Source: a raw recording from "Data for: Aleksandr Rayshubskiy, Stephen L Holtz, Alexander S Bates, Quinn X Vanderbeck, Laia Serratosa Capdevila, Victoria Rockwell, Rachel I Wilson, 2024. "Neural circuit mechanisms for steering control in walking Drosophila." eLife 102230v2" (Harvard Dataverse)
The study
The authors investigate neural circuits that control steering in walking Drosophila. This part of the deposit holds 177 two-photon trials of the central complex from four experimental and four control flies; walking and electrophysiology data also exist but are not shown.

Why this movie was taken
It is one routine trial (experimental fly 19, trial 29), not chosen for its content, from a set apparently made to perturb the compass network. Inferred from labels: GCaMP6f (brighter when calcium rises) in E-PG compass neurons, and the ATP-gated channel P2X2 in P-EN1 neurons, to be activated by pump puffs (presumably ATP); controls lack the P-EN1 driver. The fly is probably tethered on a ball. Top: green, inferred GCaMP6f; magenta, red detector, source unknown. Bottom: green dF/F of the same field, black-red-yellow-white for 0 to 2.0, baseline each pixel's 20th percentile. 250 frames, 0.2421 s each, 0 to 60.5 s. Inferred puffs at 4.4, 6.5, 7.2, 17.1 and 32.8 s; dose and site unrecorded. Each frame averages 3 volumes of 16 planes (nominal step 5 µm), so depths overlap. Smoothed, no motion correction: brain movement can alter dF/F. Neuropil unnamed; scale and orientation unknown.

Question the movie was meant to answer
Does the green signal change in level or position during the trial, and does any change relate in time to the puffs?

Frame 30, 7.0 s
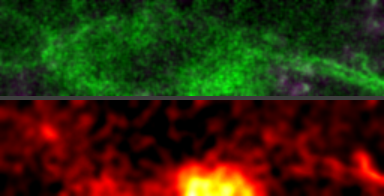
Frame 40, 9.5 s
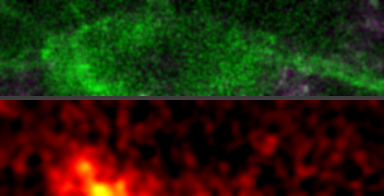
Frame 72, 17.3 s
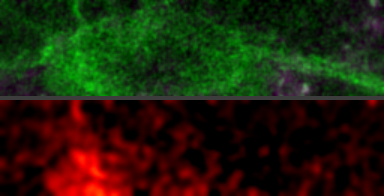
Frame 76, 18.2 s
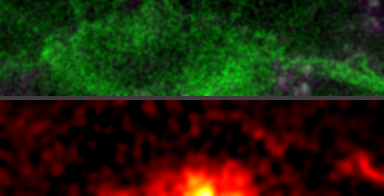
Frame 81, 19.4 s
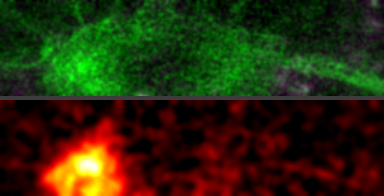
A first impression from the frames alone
Three of five puffs are followed within about half a second by E-PG activity at the same low tract-side site. Seen: new E-PG activity starts at the lower field edge on the tract side at 6.8, 17.5 and 33.0 s, after puffs at 6.5, 17.1 and 32.8 s. The old limb was strong before the first two and nearly silent before the third. The case at 17.1 s is the strongest, because the bump had held one limb since 9.5 s. Known: P-EN cells excite E-PGs at shifted positions. Inference: P2X2-driven P-EN1 cells seed a bump there, even with no strong bump to push. Against: the 4.4 s puff did not clearly displace the bump, the 7.2 s puff found it already on this side, and a weaker patch appeared on this side at 31.1 s without a puff.

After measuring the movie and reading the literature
Puffs send the compass bump to one side
In two flies whose turn-signalling neurons carry an ATP-gated channel, 13 of 14 testable puffs were followed within 0.7 seconds by compass activity on the same side of the ring, an effect the authors themselves describe in their Methods.

E-PG neurons hold the fly's heading as one patch of activity, the bump, on a ring. P-EN1 neurons normally move it during turns. Here P-EN1 cells are made sensitive to ATP, and brief puffs were given. P-EN1 activity itself was not imaged, so the cause is inferred.

The observation holds: 3 of 5 puffs, or 3 of 4 when the bump was not already at the site. Activity on the low tract side rose from 0.02-0.05 to 1.0-1.5 within 1-1.5 s, with onsets near 0.3 s. In two of the three the opposite limb darkened at the same time. The 4.4 s puff failed. Arrivals also occurred later without puffs.

It repeats in 6 of 6 puffs in another trial of the same fly and 4 of 4 in a second fly. Together, 13 of 14 eligible puffs were followed within 0.7 s, in three movies from two flies. In the second fly the bump was never there in 59 active frames away from puffs.

The controls are weaker than their raw count of 0 of 9 each. One is too dim. In the other only 5 puffs were eligible: 0 of 5 arrivals within 0.7 s, which alone is not significant, but 5 of 5 between 1.28 and 1.78 s (chance 0.51, p=0.036, not stable over thresholds). Hand-timed puffs on a regularly visiting bump could do this. So the short latency, not the landing place, separates these flies, and the genotype claim rests mainly on the paper's four flies per group.

The best explanation is that the pipette activates one P-EN1 subset each time, and these excite E-PGs in one sector. The source paper says so nearly outright: the bump 'tended to jump to the same location in every trial', and jumps are rare without the driver. P-ENs are known to excite E-PGs.

Averaging 16 planes and three volumes cannot create puff-locked transfer between limbs, but it blurs latency to about a frame and mixes depths, so ring angle is uncertain. The crop cuts off the lower arc, where the landing patches touch the edge. 'Same site' therefore means same side, and a jump cannot be told from a quick sweep through the hidden part. Rigid shifts were small in this movie but reached 9 px in the registration of trial 14, and axial movement was not measured.

What remains is that 6 of 13 arrivals followed a weak visible bump, with no detected dependence of landing size on prior size. Only 3 of the 6 had a dark lower edge beforehand, so seeding is untested. Whole-ring imaging with P-EN1 signals would settle it.

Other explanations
1) Spontaneous movement (about 3%): for, unpuffed arrivals in fly 19, also frequent in trial 14; against, 13/14 within 0.7 s, and none unpuffed in fly 17.
2) Hand timing of puffs (contributor likely; sole cause about 5%): the authors timed puffs to get large jumps, so uniform-time nulls are too lenient. Restricting nulls to eligible moments removes only part of this. The control's 5/5 arrivals at 1.28-1.78 s may be such timing on a bump that visits about every 6-7 s.
3) ATP or pressure effect without the driver (about 4%): the control's late arrivals are the evidence for it; against, the different latency, p not stable over thresholds, and the paper's rare control jumps.
4) Brain or focus movement (about 2%): small shift in the main movie. In trial 14 the tract registration jumps by up to 9 px, unresolved. Axial movement was not measured.
5) Bump sweeps through the hidden lower arc, rather than jumping or being seeded (about 50% for the path): peaks at 210-230 deg precede -50 deg in several events. Compatible with the best explanation.

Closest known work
PMC12279373 (opened): nearest, and the source. Same flies, puff-evoked jump, common landing site and control; what is left is only puffs onto a weak visible bump. PMC5440168 (opened, passages): P-EN activation excites E-PGs ex vivo; no local landing site in walking flies in the passages read. PMC10881397 (opened, passages): ATP/P2X2 in the bridge but in PFL2 cells. PMC10881393 (opened, passages): no P2X2 match found. Green et al. 2019, which the source cites for method and jump: not read; guessed ids were not in the collection.

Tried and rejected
The first count of 0/9 for control fly01 was misleading: only 5 puffs were eligible, and a 1.2 s window hid arrivals at 1.28-1.78 s. Control fly04's tract-side sector is too dim (threshold 0.09 dF/F); its whole-profile change was at chance (p=0.35). fly19_trial11 is streaks. Vector-average phase was not used, because part of the ring is out of field. Searches did not return Green et al. 2017 or 2019. Not run: the other 171 trials, walking data, axial movement.

